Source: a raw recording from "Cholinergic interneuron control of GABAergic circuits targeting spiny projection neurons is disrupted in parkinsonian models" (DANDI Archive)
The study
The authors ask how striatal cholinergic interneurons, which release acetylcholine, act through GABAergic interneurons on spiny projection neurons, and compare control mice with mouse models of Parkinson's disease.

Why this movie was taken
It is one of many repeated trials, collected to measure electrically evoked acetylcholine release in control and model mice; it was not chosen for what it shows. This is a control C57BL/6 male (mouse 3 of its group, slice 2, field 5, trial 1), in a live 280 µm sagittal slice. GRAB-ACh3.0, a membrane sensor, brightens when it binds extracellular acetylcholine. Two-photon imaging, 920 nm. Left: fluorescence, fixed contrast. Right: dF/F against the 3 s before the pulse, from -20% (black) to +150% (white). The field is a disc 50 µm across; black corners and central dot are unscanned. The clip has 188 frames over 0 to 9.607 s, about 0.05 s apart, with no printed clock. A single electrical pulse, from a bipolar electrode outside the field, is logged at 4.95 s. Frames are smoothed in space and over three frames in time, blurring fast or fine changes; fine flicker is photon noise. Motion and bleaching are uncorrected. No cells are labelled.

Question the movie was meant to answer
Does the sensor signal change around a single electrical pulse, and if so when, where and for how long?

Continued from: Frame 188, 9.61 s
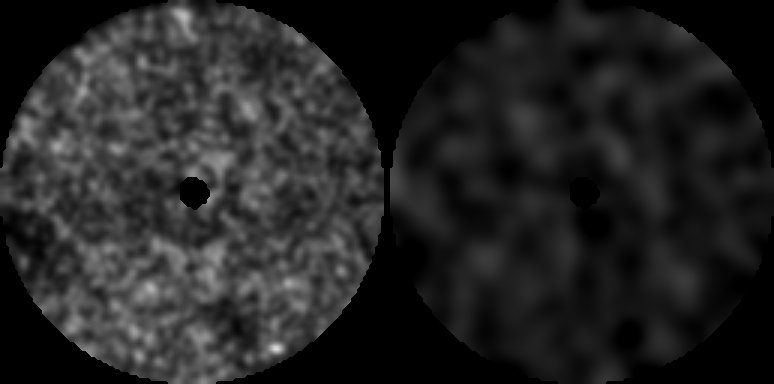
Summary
Striatal cholinergic axons branch densely among other neurons' processes, so synchronous firing can raise acetylcholine throughout a small patch while acetylcholinesterase rapidly removes it. From 0 to about 4.8 s the tissue was at rest: GRAB-ACh3.0 only dimmed by about 1% per second, probably from bleaching, compatible with low, unsynchronised release or silent axons. The signal began rising at 4.88–4.93 s, a slight lead over the 4.95 s pulse that three-frame smoothing can explain. It averaged about 54–58% dF/F over the neuropil at 4.98–5.03 s and was falling on average by 5.09 s. It then halved about every 0.15 s, was down to a tenth of its peak by 5.55 s and lost that residue by about 6 s. One brief volley from many axons, followed by hydrolysis and slower sensor unbinding, probably explains this course. Sensor-poor pockets, possibly cell bodies, vessels or fibre bundles, responded weakly. No second transient was seen up to 9.61 s.

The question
Yes: the sensor signal changes around the pulse, and this movie answers clearly for the field-wide response, partly for its fine detail. Frames from 0 to 4.83 s show the baseline; 4.88–4.98 s the rise; 4.98–5.03 s the crest; 5.09 to about 5.9 s the decay. The rise covers almost all sensor-bearing neuropil, sparing mainly sensor-poor pockets and a weakly responding area by the lower margin. It falls to half its peak about 0.2 s after the pulse and is gone within about 1 s, with no detectable change afterwards except the slow dimming. Exact latency, spread and release sites cannot be resolved through smoothing, scan timing and noise. One trial, without blockers or unstimulated sweeps, strongly suggests but does not prove that the pulse evoked acetylcholine release, and offers no comparison with model mice.

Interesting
1. The centre both rose and fell about 50 ms, one scan, before the margin. Other fields show the same order on the rise, so this is most likely scan order rather than a spreading wave or slower clearance at the edge; confidence is high. What remains is uneven size: one edge reached about 90% while tissue of similar baseline brightness by the lower margin reached only 20–35%. Two trials of another field in this mouse gave similar response maps, so such unevenness is probably a property of the tissue. Release density, sensor level and background could all cause it. Repeating trials here, puffing saturating acetylcholine and staining for cholinergic axons would separate them.

2. The signal lost about a fifth of itself per scan, with no visible rebound. The decay is clear; its cause is not. A field in another control mouse took about 0.6 s, not 0.2 s, to fall to half, so a fixed sensor unbinding rate is unlikely to explain both. In other slices, inhibiting acetylcholinesterase prolonged the response to one pulse (PMC13449880). A low dose of inhibitor here should do the same if hydrolysis limits the decay; brief acetylcholine puffs onto sensor-expressing cells would measure unbinding.

3. No undershoot or second volley followed, although cholinergic neurons can pause or rebound. Firing may have recovered unseen, or tone may be too low to reveal a pause; confidence in either is low. Cell-attached recording during imaging would show firing, muscarinic block of the sensor its resting signal, and paired pulses with M2/M4 and D2 antagonists any hidden suppression of release.

